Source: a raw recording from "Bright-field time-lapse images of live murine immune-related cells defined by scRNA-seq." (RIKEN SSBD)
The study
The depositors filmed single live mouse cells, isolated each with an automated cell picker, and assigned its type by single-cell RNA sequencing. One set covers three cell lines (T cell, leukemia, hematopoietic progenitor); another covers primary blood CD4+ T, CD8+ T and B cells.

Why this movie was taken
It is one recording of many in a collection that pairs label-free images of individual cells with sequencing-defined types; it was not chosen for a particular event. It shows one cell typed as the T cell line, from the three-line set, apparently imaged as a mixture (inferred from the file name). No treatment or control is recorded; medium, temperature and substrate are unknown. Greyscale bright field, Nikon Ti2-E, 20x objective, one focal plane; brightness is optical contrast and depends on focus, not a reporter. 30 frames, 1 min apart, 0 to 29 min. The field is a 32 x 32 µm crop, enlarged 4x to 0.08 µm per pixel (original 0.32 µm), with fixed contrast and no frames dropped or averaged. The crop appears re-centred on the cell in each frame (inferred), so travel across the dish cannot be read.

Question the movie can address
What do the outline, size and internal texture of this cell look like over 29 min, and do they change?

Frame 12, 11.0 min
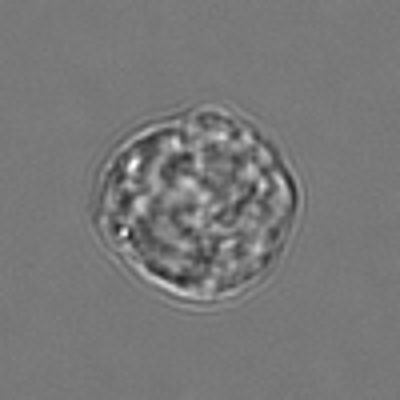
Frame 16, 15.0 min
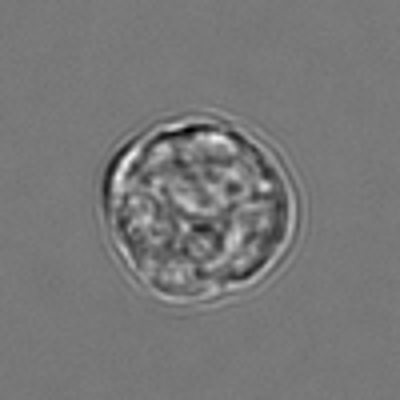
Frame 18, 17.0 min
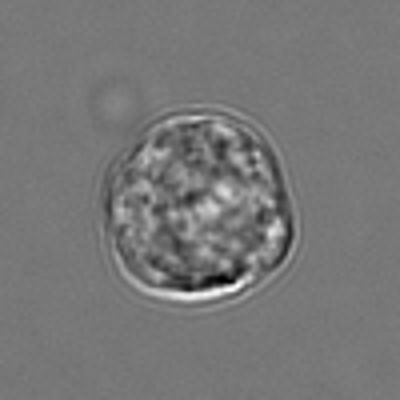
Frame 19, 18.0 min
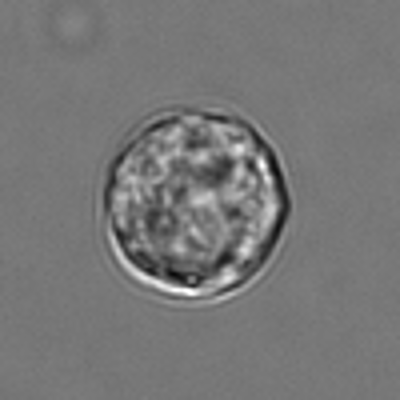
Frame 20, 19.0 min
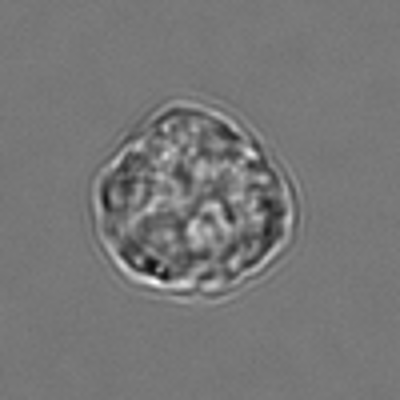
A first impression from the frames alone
A background particle seems to pass the cell on a nearly straight path, suggesting relative travel of about 5-7 µm/min and possible rolling. Seen: a faint disc lies outside the cell at 13 and 14 min, cannot be found at 15-16 min, and a similar disc appears on the other side at 17 and 18 min. By eye it steps about 5 µm (13-14 min) and 7 µm (17-18 min). The gap needs about 7 µm/min along a line through the cell's position, so one particle passing over or under the cell fits. Faint smudges at the field edge at 1-3 min seem to move the same general way. Inference: if the crop follows the cell and the particle rests on the dish, the cell itself travels at this speed, which the background says cannot be read. A sphere about 15 µm wide rolling without slip at 6-7 µm/min would turn about 45-55° per minute, enough to replace the optical section between frames. That could explain the rapid loss of texture and part of the outline change without strong cortical activity. A particle drifting in the medium past a still cell is an equal alternative.

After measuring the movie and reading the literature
Round T cell travels past a fixed speck
Faint background marks show that one round mouse T-line cell moved about 125 µm in 25 minutes (about 160 µm in 29, less securely) along a nearly straight, stop-and-go path relative to those marks; what moved it, and whether it rolled, is untested.

Not tested, and not testable from this crop: what moves the cell. Neighbouring cells are not in view, and the reference marks cannot be assigned to dish or optics.

This T-line cell is round, about 17 µm across, and stays centred because the crop follows it. A faint disc lies below it at 13-14 min and above it at 17-18 min. The seemingly empty background holds a weak fixed pattern that can be registered with cell and disc masked (median correlation 0.59; 240 unrelated pairs reach at most 0.44). In pattern coordinates the disc is at the same point within 1 px in 3 of 3 measured frames, and at 15-16 min it should be behind the cell. So it is one speck, fixed to the background, and the cell passes it. A particle drifting past a still cell is very unlikely.

Relative to the pattern the cell travels 124.5 µm net over the first 25 min and 163 µm over 29 min if two corrected late steps are accepted, one of them insecure. Median speed is 6.0 µm/min, straightness 0.92, with near stops in 3 of 29 steps. The raw files are re-centred crops enlarged fourfold, with no frames averaged; re-centring hides the travel and cannot create agreement between disc and pattern. A dish or stage sliding under fixed optics could create it (about 15%). Halo locking was tested: a wider mask gave the same shift in 27 of 29 steps.

Of 5 other movies, one round progenitor cell travels similarly, one leukemia cell crawls, and 3 T-line cells hardly move. Straight travel is therefore 1 of 4 T-line cells, and no claim is made for the line. The cell has no elongation or front-rear difference, which the same measure finds in the crawling cell. Slow flow with sticking pauses is the simplest account (about 60%), ahead of active travel (about 20%).

Rolling is compatible but not shown. Texture correlation falls with speed (-0.55, n=28), also when sharpness change is allowed for, and the loss is near that of a simulated 40° roll. Against it, outline change does not follow speed (0.03), so the proposed explanation of outline change fails; texture renews during pauses too; no displaced texture peak appears; the relation weakens when rotation and shift are fitted; and one granule, if correctly followed, moved too little for rolling without slip.

Floating of suspension cells during imaging is known (PMC6706139). What is left is one measured track, and the practical point that cell travel can be recovered from these crops.

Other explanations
1. Active travel by the cell, about 20%. For: pauses, direction persistence, small changing bumps. Against: no polarity or front-rear difference; a model paper finds adhesion-free swimming slow.
2. Dish or stage slides while pattern and disc sit in the optics or on the camera, about 15%. Not excluded: disc and pattern agree in either case, and the test by trail marks of the crawling cell was inconclusive. Against: 3 of 5 other movies show almost no travel, but none is from this plate. One of 15 movie pairs gave a high pattern match (plates 2 and 3), at a shift that aligns the two cells within about 5 px, so probably halo residue; absence of other matches is weak because sensor areas need not overlap.
3. Particle drifting past a still cell, under 3%: the disc is fixed to the background within 1 px in 3 of 3 frames.
4. Two different particles, under 2%: same pattern point.
5. Rolling without slip (about 40° per minute). Mixed, see best explanation. One dark granule, chosen after viewing, seems to persist over 23-26 min while the cell travels about 36 µm, moving backward about 6 µm relative to its centre. If it is one granule, this fits only slow, slipping rotation; no-slip rolling would need over 200°. n=1, identity unproven.

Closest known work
Nearest: PMC6706139 (opened at passages): suspension cells such as Jurkat float through the dish unless held under agarose. Same: an unheld T-line cell moves during imaging. Left as new: only the measured track of this cell, recovered from a re-centred crop.
PMC11355451 (opened at passages): aligns frames of multi-sample time-lapse using background features. Same: background as position reference. Differs: corrects stage drift, not crop motion around one cell.
PMC12994749 (opened at passages): bleb-based T cell migration, adhesion-free swimming judged slow. Differs: model and gels.
PMC4968475 (opened at passages): translation and rotation of spheres near a wall in flow. Differs: imposed, measured flow.
PMC11520405 (abstract only): immune cells can exceed 10 µm/min, so the speed is ordinary.

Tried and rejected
Near-zero registration peaks in late frames: rejected as halo or noise locking.
Whole-texture rotation and shift fits: best score for neighbouring frames 0.30, for frames 15 min apart 0.25, so no angle readable; plate 13 cell 0.52 and 0.30. With this fit, the link to speed weakens (-0.23, p=0.23).
Tracking of a C-shaped internal structure at 19-22 min: inconsistent.
Texture flow in the travel frame: none in the main cell; the progenitor's peak (0.113, 5 px backward) lies within its null (95% 0.118). The null is a rotation of the map and cannot test a peak at the centre. The simulated roll is noise-free with rigid random texture, so its values are a guide only.
Cross-movie pattern comparison: first version suspect, second failed numerically, third used.
Dish or optics by trail marks in the leukemia movie: inconclusive.

